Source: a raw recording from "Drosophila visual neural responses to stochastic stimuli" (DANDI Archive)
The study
The authors alter ion channel expression in single cell types of the fly motion-detection circuit and ask how input timing relates to the speed tuning of the direction-selective T4 (light-edge) and T5 (dark-edge) cells. T4 receives excitation from Mi1 and Tm3 and inhibition from Mi4 and CT1.

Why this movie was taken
It is one of many recordings across genotypes and controls, made to compare T4/T5 responses; it was not chosen for its content and may be uneventful. A living female fly with RNAi against the potassium channel slowpoke in Tm3 is imaged in the optic lobe by two-photon (930 nm). GCaMP6f in T4/T5 brightens as calcium rises. Left: fluorescence, fixed contrast. Right: dF/F against each pixel's 25th percentile in this clip, black -38.8% to white +399.6%. The clip covers 0 to 59.69 s in 195 frames, about 0.31 s apart, each averaging 4 raw frames (first 780 of 12762), so faster changes are blurred. Times assume 13 Hz; a header says 3 Hz, taken as an error. The session used visual stimuli, but those shown here are not stored. Stripes or uniform flicker are probably stray stimulus light; motion-correction jumps and black margins are possible. No scale; orientation uncertain; no structures labelled.

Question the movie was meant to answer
Do T4/T5 calcium signals change during the visual-stimulus session in this genotype and, if so, where and when?

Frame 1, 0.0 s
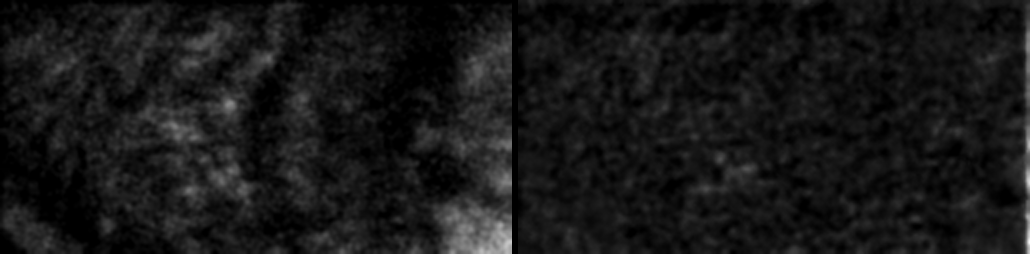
T4 and T5 neurons are the fly's first strongly direction-selective cells. T4 computes light-edge motion in the medulla and T5 dark-edge motion in the lobula, and both send axons to the lobula plate, where terminals sort into four layers by preferred direction. T4 compares inputs with different timing: excitation from Mi1 and Tm3, shaped by inhibition from Mi4 and CT1. Here RNAi targets slowpoke, a calcium-activated potassium channel, in Tm3. Losing it probably alters how Tm3 repolarises and so the timing of what T4 receives. T5 lacks major direct Tm3 input, so it should be less affected, but both types carry GCaMP6f and this frame cannot separate them.

At the start most of the labelled neuropil sits near its resting calcium level. The fluorescence outlines patchy, streaked arbors and a brighter mass near one corner, but that brightness may reflect dense processes or high expression, since dF/F there stays low. A small cluster within the central arbors is modestly above its own baseline, perhaps a few terminals driven by a local stimulus or spontaneously active; noise is also possible in one frame. The intense strip along one border is probably a motion-correction margin. Later frames must show whether this cluster rises, fades or spreads.

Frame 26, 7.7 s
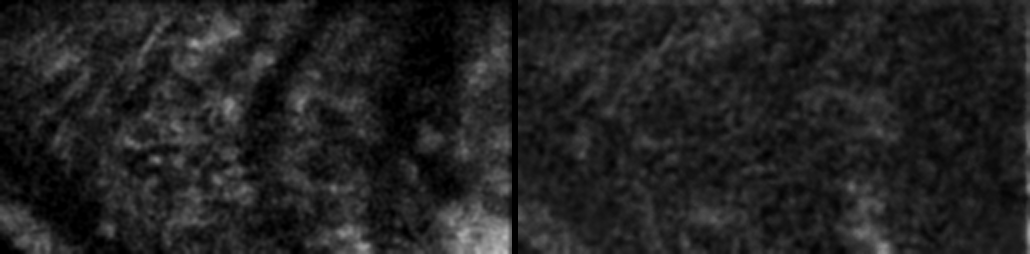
A group of T4/T5 processes has probably just raised its calcium after several quiet seconds. Up to 6.5 s the arbors stay near baseline with only scattered flicker, and the small central cluster from the start is gone by 1.2 s, so it was a brief transient or noise. From 7.4 s a narrow strip of neuropil across the dark gap rises above its own baseline, most strongly in its lower part by 7.7 s. A second dark band separates this strip from the bright corner mass. Fainter rises accompany it in the upper part of the strip and along thin parallel neurites on the far side of the arbors.

If this is neural, the likely cause is a pattern or edge driving many retinotopic positions at nearly the same time: depolarisation opens voltage-gated calcium channels and GCaMP6f reports the influx. The neurites sharpen at the same moment, so a small shift in focal depth could contribute, but the arbors keep their place. The corner mass barely changes, which argues against a uniform gain in light. Persistence or spread of the strip's signal would help decide.

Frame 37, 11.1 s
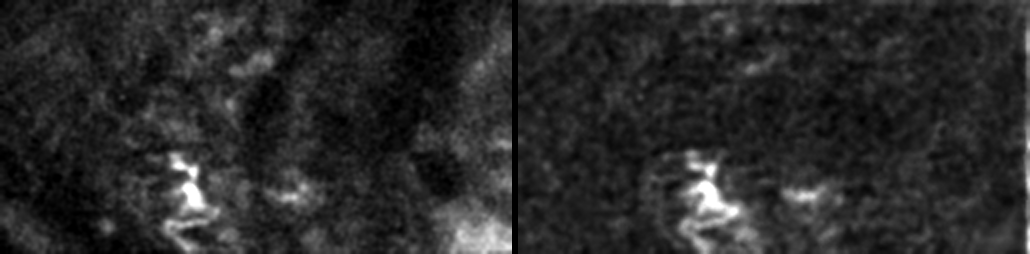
Separate groups of T4/T5 processes raise calcium one after another, ending with the strongest response so far. The strip across the dark gap spreads along its length by 8.3 to 8.6 s and fades by about 9.5 s, which favours a real transient over noise. Meanwhile the parallel neurites and one compact focus in the upper arbors brighten from 8.9 to 9.8 s, then largely decay by 10.5 s. A small site then lights at the lower limit of the imaged arbors, and by 11.1 s a branched structure just above it is several-fold above baseline, with a weaker focus across the dark gap.

The cells probably receive local excitation at different retinotopic positions, as a changing pattern could provide; without stimulus records, spontaneous activity remains possible. The branched shape suggests processes of one or a few cells, and the two simultaneous foci could be linked compartments or separate cells. The arbors above stay near baseline while these sites are several-fold up, which argues against a general light change, though tissue movement may distort the outlines.

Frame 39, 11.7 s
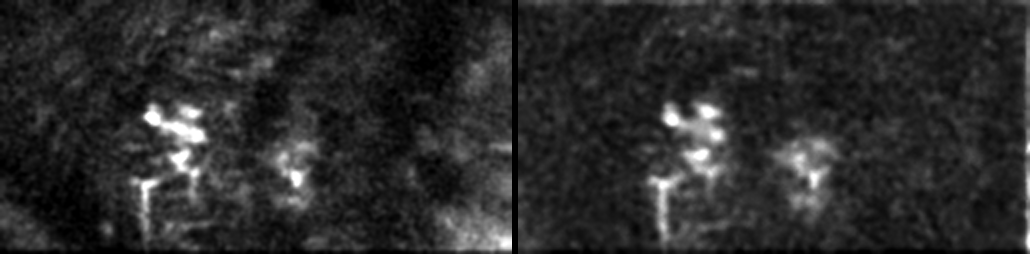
Activity is passing from one set of T4/T5 processes to the next, moving from the lower limit of the imaged field up into the arbors. The hooked neurite active at 11.1 s dims at 11.4 s and is nearly gone by 11.7 s. A second neurite beside it lights at 11.4 s with a bright mass farther in, and by 11.7 s the strongest calcium sits in several separate foci deeper still. The cluster across the dark gap shifts the same way, though its lower part fades more slowly.

This succession is probably an edge crossing neighbouring points of the retinotopic map, each cell depolarising and then recovering as GCaMP6f signal decays. Spontaneous spread is less likely but possible. The new neurite and corner mass hold position, so tissue drift cannot explain the advance. The earlier structure now looks like one of several cells activated in turn, and the parallel advance favours linked dendritic and axonal compartments, though two separate retinotopic populations would also fit.

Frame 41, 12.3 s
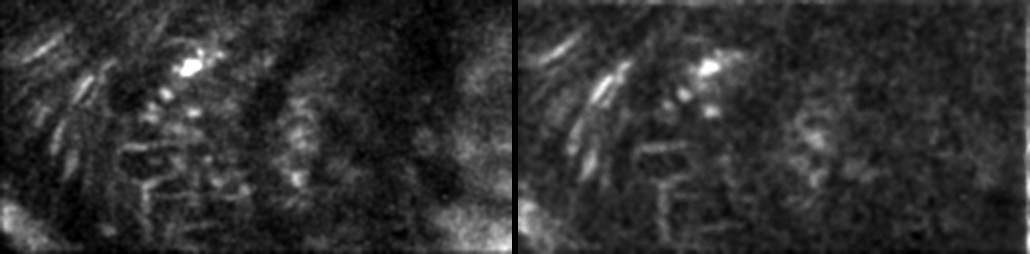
The wave of T4/T5 activity moves still farther from the lower limit of the imaged field, with each site recovering as the next is recruited. The branched neurite and the lower foci of 11.7 s fall sharply by 12.0 s, leaving two compact foci farther in. By 12.3 s these have dimmed and the strongest calcium lies deeper still. Loss within about 0.3 to 0.6 s fits brief depolarisation followed by calcium clearance, and the orderly advance still favours a moving edge crossing the retinotopic map.

The cluster across the gap shifts the same way at 12.0 s, then fades without an equally strong successor, which weakens the idea of tightly linked compartments.

The parallel neurites and the far corner patch also brighten. Their rise comes as the wave reaches the neighbouring arbors, and the arbors keep their place, so calcium in axons or other fibres is a likely reading. Faint thin processes sharpen at the same time, so a focal shift may contribute, but it cannot easily explain the ordered wave.

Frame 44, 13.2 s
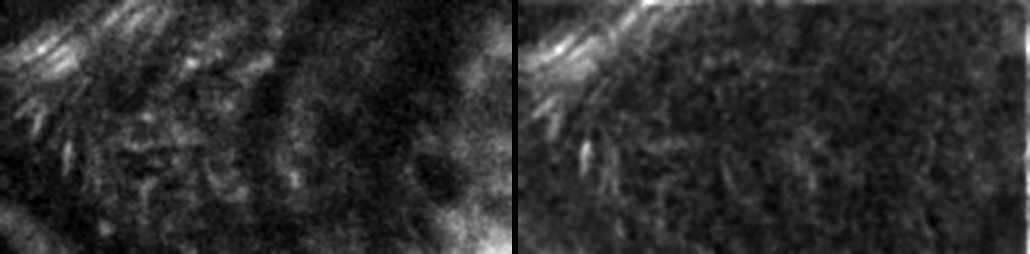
The wave of T4/T5 activity leaves the arbors past its deepest site, and the arbors return to rest. The smaller foci are almost gone by 12.6 s. The deepest one still glows then, dims sharply by 12.9 s and is near baseline at 13.2 s. It stays in place as it fades, which points to calcium clearance and GCaMP6f unbinding rather than displacement. The cluster across the gap also subsides. No new focus appears deeper in the arbors, so the edge has probably left the receptive fields of the responsive cells there, or the stimulus stopped.

The parallel neurites take up the same order: the lower, inner ones peak at about 12.3 to 12.6 s and the upper, outer ones at about 13.2 s, until a broad band of the bundle is above baseline. This continues the direction of the wave, so they are probably axons or other T4/T5 fibres activated in turn. Thin processes appear, bend and blur along the bundle, so a focal shift may add to it, but the arbors beside them hardly move. The neighbouring corner patch loses its rise after 12.3 s, early in the same sequence.

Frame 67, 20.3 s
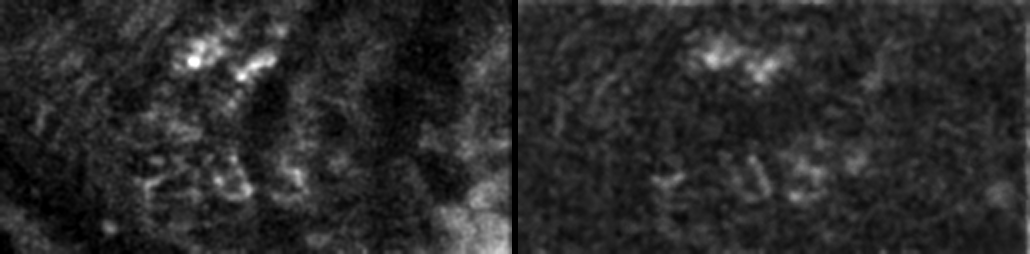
Two neighbouring groups of T4/T5 processes in the upper arbors raise their calcium together after about five mostly quiet seconds. The arbors lie near baseline at 14.5, 15.7 and 17.8 s. At 16.6 s a small ring-shaped focus appears, but the tissue shifts in that frame, so it is weak evidence of activity. The upper groups begin to rise at 18.8 s and are more than doubled by 20.3 s. They brighten where arbors were already visible, which favours calcium influx into resident processes over new tissue entering the plane. A local stimulus reaching adjacent retinotopic points could drive both, though spontaneous activity is possible, and no travelling order is evident yet.

Processes in the lower arbors, on both sides of the dark gap, rise more weakly from 18.8 s. Their outlines also sharpen, so focus may contribute. A rounded profile in the corner mass rises more slowly, to about 70% above its baseline by 20.3 s.

The parallel neurites lost both their signal and their visible outlines by 14.5 s. Dim fibres would disappear in this way once their calcium fell, so the loss does not by itself favour tissue movement.

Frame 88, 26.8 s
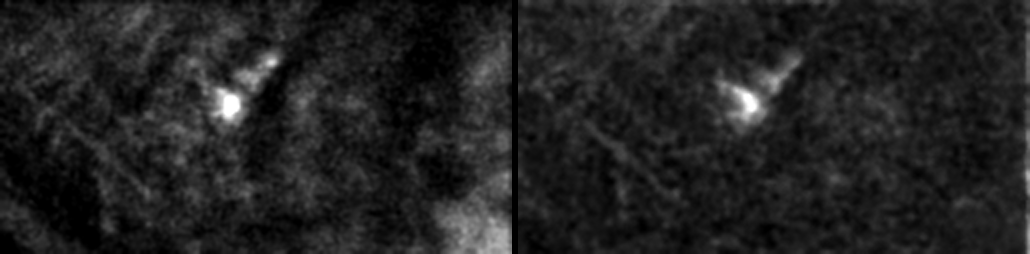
A second wave of T4/T5 activity, weaker than the first, crosses the arbors in the same direction while one upper process holds high calcium far longer than any wave site. That process peaks at 21.2 s, keeps its shape and place through 23.4 s and fades by about 24.9 s; its neighbour, active with it at 20.3 s, is quiet by 21.5 s. Sustained or repeated depolarisation probably keeps calcium entering, since slow GCaMP6f decay alone would hardly leave it so bright for two seconds.

The wave starts at 23.1 s in the lower arbors on both sides of the gap, reaches mid-arbor foci by about 24.0 s, and at 24.3 s lights upper processes on both sides, including the neighbour again. By 24.6 to 24.9 s only a diffuse rise remains high on the far side. The sites are faint and the order less clean than before, but an edge crossing the retinotopic map fits both.

At 25.8 s a weak ring-shaped profile lies near the long-active segment, and by 26.8 s a much stronger focus with a tapering process lies farther in along the gap. The tissue jolts at about 26.5 s and resident detail blurs, so the focus may be a newly active cell or a different part of the tissue, rather than calcium spreading along the first process.

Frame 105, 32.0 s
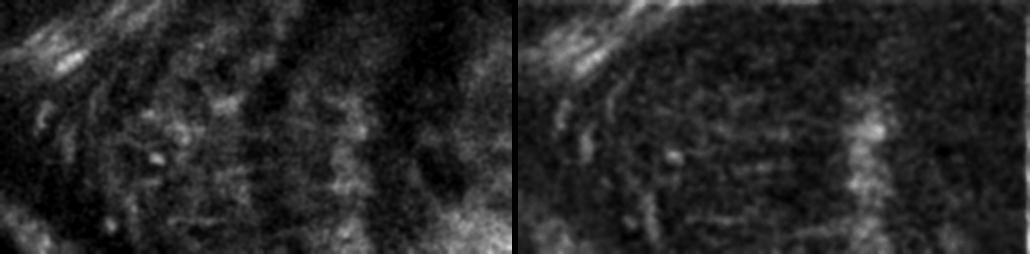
The isolated focus of T4/T5 activity peaks and ends, and after a quiet spell a long strip of neuropil brightens. The focus strengthens in place until 27.4 s, then fades, remaining faint at 28.6 s and reaching baseline by 28.9 to 29.5 s. That fits calcium clearance, but resident arbor detail returns over the same period, so a shift back in imaging plane may contribute. The arbors then stay quiet through 31.1 s, apart from a blurred tissue jolt at 30.5 to 30.8 s.

From 31.4 s the strip across the dark gap, the one active at about 8 s, begins to rise at its lower end, and by 32.0 s it is up along much of its length. Unlike the earlier waves, most of the strip rises within about half a second. A wide pattern, or an edge lying along this axis of the map, may be driving terminals that share a preferred direction, since such T4/T5 axons occupy one lobula plate layer, though this strip's identity is unknown. Its alignment with existing tissue argues against stray light. The parallel neurites appear again from 31.4 s, upper ones first. The arbors hold their place by 32.0 s, so calcium in these fibres is likely, with a focal shift still possible.

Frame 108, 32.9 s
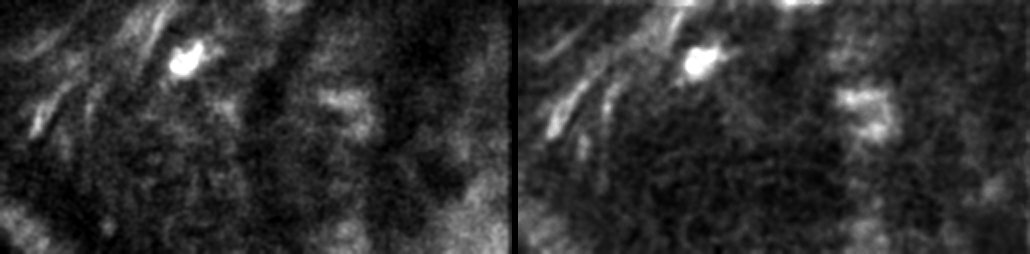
One small group of T4/T5 processes in the upper arbors fires strongly, while activity in the strip across the gap concentrates in its upper part. At the new site calcium rises faintly at 32.3 s, lights several beads at 32.6 s and fills a compact mass by 32.9 s, reaching the top of the dF/F range. The beads are probably varicosities or fine branches of one or a few cells under strong depolarisation, with calcium entry outpacing clearance. Build-up in one place favours real influx over new tissue entering the plane.

The whole strip keeps rising until 32.6 s, which supports a drive reaching many positions together. By 32.9 s its upper processes remain most active, in a hooked profile, while the middle dims and the lowest end stays moderately raised, so excitation is becoming more local. The overlap with the new focus could reflect one stimulus reaching both sides.

Along the parallel neurites, activity moves from the upper, outer fibres toward the lower, inner ones, opposite to the order in the first wave. Fibres activated in turn explain this better than a general shift of the tissue, although bending and changing sharpness mean that movement may still alter outlines.

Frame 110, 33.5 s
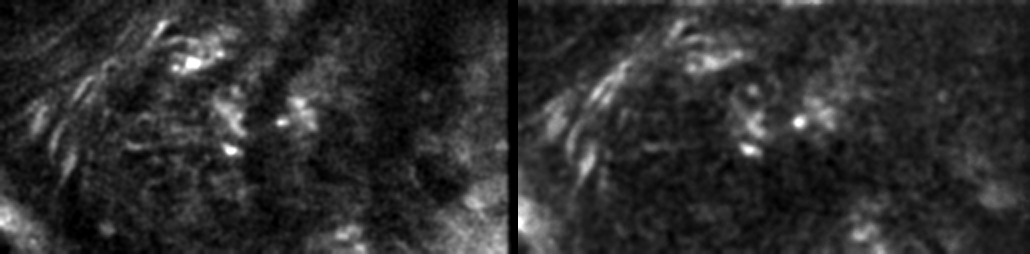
Calcium activity passes from the upper arbors to processes on both borders of the dark gap. The compact mass at 32.9 s separates into a row of beads by 33.2 s, and by 33.5 s these have fallen to a modest rise over baseline. They stay visible in fluorescence, so part of their brightness is resting signal from resident varicosities; the drop in dF/F fits calcium clearance after a brief drive.

As they fade, a streak and a compact focus light farther along the near border, where only a faint ring showed at 33.2 s. Across the gap, the hooked profile breaks up into weak patches, then a bright punctum and a cluster appear nearer the gap. A stimulus moving to neighbouring retinotopic points could recruit both sides, or separate cells could be firing spontaneously.

In the parallel neurites activity has reached the lower fibres, in step with the arbors. The arbors themselves hold position, so calcium clearance probably explains most of the hooked profile's loss, although sharpening detail means a small focal change may exaggerate the new foci. Two steps are too few to call this another ordered wave.

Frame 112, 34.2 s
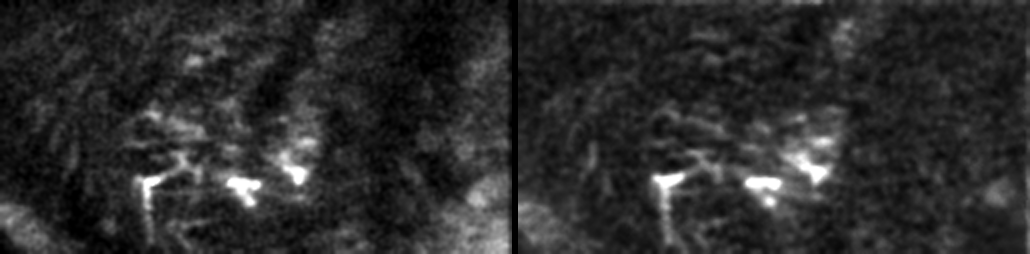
T4/T5 activity keeps advancing on both borders of the dark gap, toward the lower arbors, so the third step that was missing at 33.5 s now favours an ordered wave. On the near border the streak and focus brighten in place at 33.8 s while a small site farther along lights. By 34.2 s the first two are nearly gone and that site has become a compact mass at the top of the dF/F range. Across the gap, a punctum and broad patch give way to a wedge in the same direction.

A branched neurite well back from the gap also starts at 33.8 s and is intense along its length by 34.2 s, probably one or a few depolarised cells.

Each site holds position while calcium rises or clears, which fits an edge crossing the retinotopic map better than sliding tissue. The parallel advance could again reflect linked compartments. The parallel neurites fade as arbor outlines change, so focus probably still contributes.

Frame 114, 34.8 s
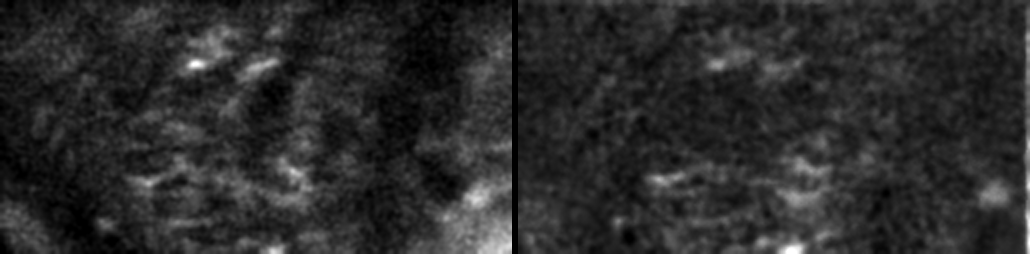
The T4/T5 wave reaches the lower limit of the imaged arbors while the sites behind it recover. By 34.5 s the compact mass on the near border of the gap has lost most of its signal, leaving its lowest bead brightest, and a new focus lights farther along at the limit of the field. By 34.8 s the bead is gone and that focus is the strongest activity left. This fourth step in the same direction strengthens the case for an edge crossing the retinotopic map, though any continuation would lie out of view.

Across the gap, the wedge gives way to a curved profile whose lower arm lights at 34.5 s, then both arms weaken, so this side advances less cleanly. The branched neurite dims as a thin process below it brightens briefly.

Calcium clearance probably drives these falls, but upper-arbor detail sharpens at 34.8 s, so a focal shift may exaggerate how fast the neurite's upright branch vanishes. A rounded profile in the corner mass, raised to nearly 90% above its baseline since 33.2 s, stays up while the wave passes, so it responds more slowly than the arbors.

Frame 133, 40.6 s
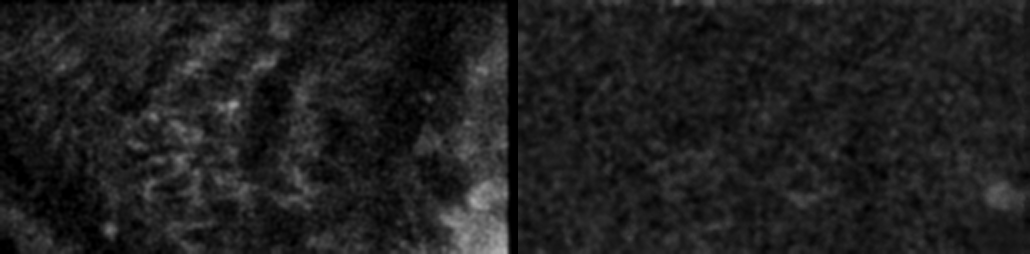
The T4/T5 cells wind down from the wave through a few scattered, weaker responses and are back near rest only by about 40 s. The wave's last focus is gone by 35.7 s. The branched neurite's upright branch is visible again then, so its loss at 34.8 s was probably partly a focal shift, although renewed calcium entry could also contribute. It fades by 37.5 s, while processes across the gap stay active longer, still weakly raised at 39.1 s. In the upper arbors one group brightens from 35.4 s and a neighbouring segment nearer the gap at 37.5 s, with no ordered sweep. The tissue jolts at 35.1 and 38.2 s, so those moments are weak evidence.

Arbor outlines remain in fluorescence at 39.7 and 40.6 s as dF/F falls almost everywhere, so calcium clearance explains the quiet better than tissue leaving the plane. The drive has probably stopped or moved outside these receptive fields.

The rounded profile in the corner mass behaves differently: it stays above baseline throughout, at about 130 to 140% around 36.3 to 37.5 s, and is still near 70%, about half its peak, at 40.6 s. It could be a cell body or thick neurite with slow calcium clearance, though slow focal drift is possible.

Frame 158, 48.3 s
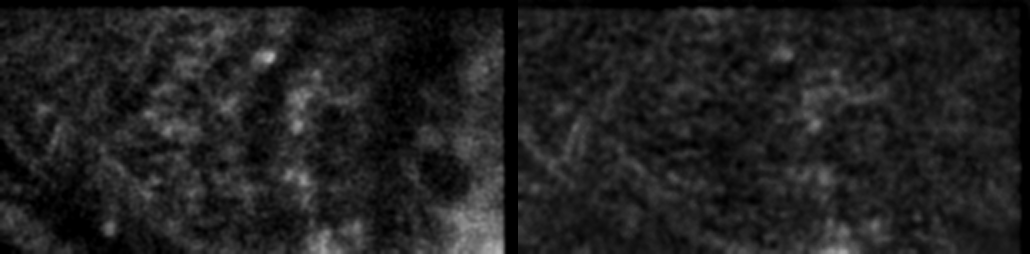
Another ordered wave of T4/T5 activity crosses the arbors, from the upper processes toward the lower limit of the field, as at 33 to 35 s. The arbors stay near rest through 44.6 s, apart from a weak rise in the lower arbors on both sides at 41.8 s. At 44.9 to 45.2 s upper processes beside the gap begin to rise; by 45.5 to 45.8 s a branched, beaded group on the far border is near the top of the dF/F range, with weaker activity across the gap. By 46.5 s the lower beads on both borders are the front, and by 46.8 to 47.1 s it has reached the limit of the field. Sites behind recover as the next light, so an edge crossing the retinotopic map fits well. Weaker patches remain in the strip and far border, and one upper focus by the gap rises again at 47.4 s, out of sequence, before fading at 48.6 s.

The parallel neurites and the far corner patch join from 45.8 to 46.2 s and weaken by 48.3 s. Curved fibres also appear and the tissue shifts slightly, so movement contributes here, but not to the ordered front. The rounded corner profile declines steadily from about 65% at 44.3 s to about 12% at 48.0 s, which favours slow calcium clearance there.

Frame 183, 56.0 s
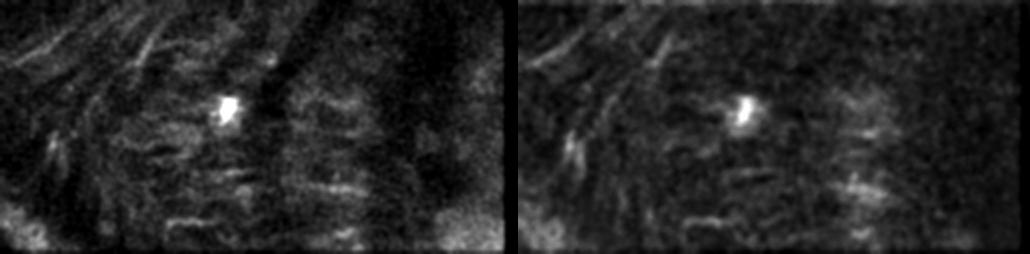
The T4/T5 cells settle into rest, then a small group near the gap fires very strongly together with the strip across it. A long, thin neurite stands out at 49.5 s and fades by 52.3 s. Arbor detail sharpens as it appears, so it probably passed through focus rather than carried a calcium signal. Lower arbors beside the gap rise weakly until 50.8 s, a small curled cluster in the near arbors rises by about 30% at 52.3 to 52.9 s, and by 53.5 to 54.8 s nearly everything is at baseline.

From 55.4 s, in a frame blurred by a tissue jolt, activity returns, and by 56.0 s a compact focus on the near border of the gap is at the top of the dF/F range, probably from strong depolarisation of one or a few cells. The strip that was active at 8 and 32 s rises again along much of its length within about half a second. Thin processes across the arbors reappear at places where they lit at 8.3 s, so they are probably resident neurites rather than arbors drawn out by movement. The parallel neurites and far corner patch rise too, as in those earlier episodes. The repeated set of sites suggests that the same kind of stimulus has returned, though a process from another depth is possible.

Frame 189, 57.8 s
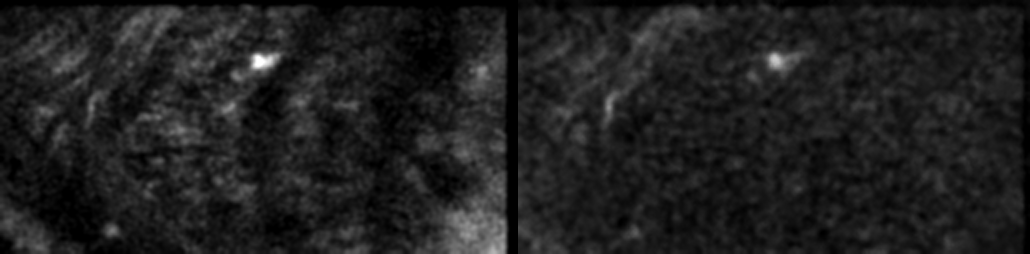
One T4/T5 response on the near border of the dark gap ends as another begins farther along the same border, toward the upper arbors. The first focus stays strong at 56.3 s, dims in place at 56.6 s and is nearly at baseline by 56.9 s, which fits calcium clearance after brief depolarisation. A second site is faintly visible then, alongside the first, so this is not one process sliding. It builds from 57.2 s into a compact focus with a tapering process by 57.8 s, probably one or a few newly excited cells. An edge could have reached another retinotopic point, but one step cannot establish a wave.

Across the gap, the strip stays active along its length through 56.6 s, then fades to near baseline by 57.5 to 57.8 s without shifting. The parallel neurites persist as it fades, so the strip's signal does not simply follow theirs, and calcium clearance is the likely cause. Blurring arbor detail may still exaggerate its loss.

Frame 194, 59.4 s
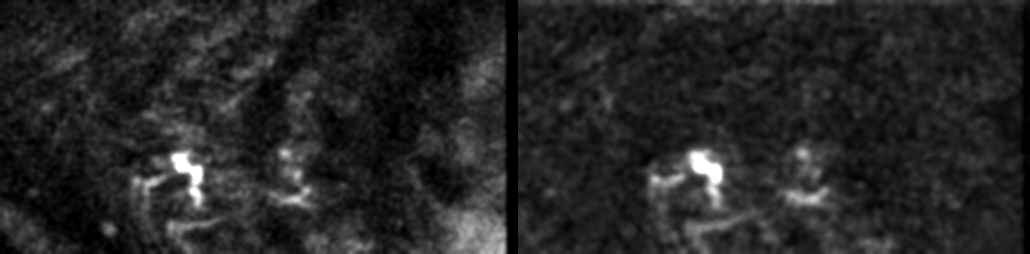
A new wave of T4/T5 activity enters from the lower limit of the imaged arbors and advances inward, just after the upper focus recovers. That focus loses most of its dF/F by 58.2 s, leaving only resting fluorescence, so its activity did not pass on to a neighbouring site. At 58.8 s calcium rises at the lower limit; by 59.1 s this site is quiet and an elongated process with a pair of beads lights farther in. By 59.4 s the beads have filled into a mass at the top of the dF/F range while the process below dims in place.

Across the gap a patch starts at 59.1 s and extends the same way, and thin neurites behind the near border light too. The sites and path closely resemble the wave at 11 to 13 s. The direction also matches the weaker one at 23 to 25 s and opposes those at 33 to 35 s and 45 to 47 s, so edges moving in different directions are probably being shown, though the stimulus is unrecorded.

This wave follows the strip and near-border responses by about three seconds, as the first wave did, which suggests a repeated stimulus sequence. The parallel neurites are fading as it begins.

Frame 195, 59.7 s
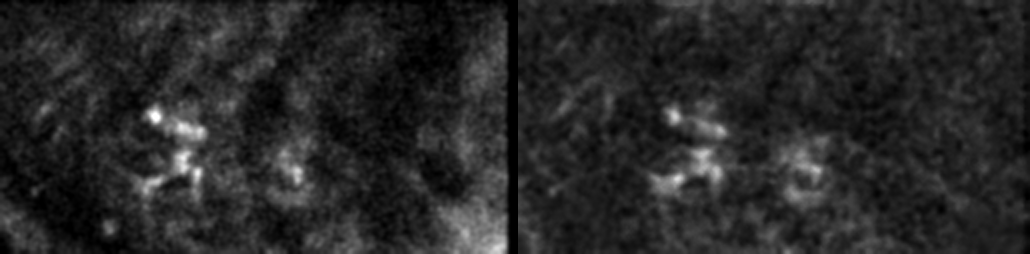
The new T4/T5 wave takes another step inward as the clip ends. The mass that was at the top of the dF/F range at 59.4 s falls to a moderate rise in place, and the process below it is nearly back to baseline, while a bead and a short neighbouring segment light farther in along the near border. Recovery behind a fresh front again fits an edge crossing the retinotopic map. Across the gap, activity spreads into a diffuse ring-like group slightly farther in, so this side advances less clearly; softer arbor outlines suggest focus may contribute.

Over the minute, T4/T5 calcium does change. Five ordered waves start near 11, 23, 33, 45 and 59 s, the first, second and fifth inward from the lower limit and the other two the opposite way. A strip across the gap rises along its length near 8, 32 and 56 s. The corner mass changes little apart from one slow, rounded profile. Other flies of this dataset, including two genetic controls, show waves in the same order and directions within about a second of these times, so visual drive is much more likely than spontaneous activity. Because controls show them too, the waves do not depend on slowpoke loss in Tm3, and this clip cannot show whether that loss changes their strength or timing. T4 cannot be separated from T5 directly.

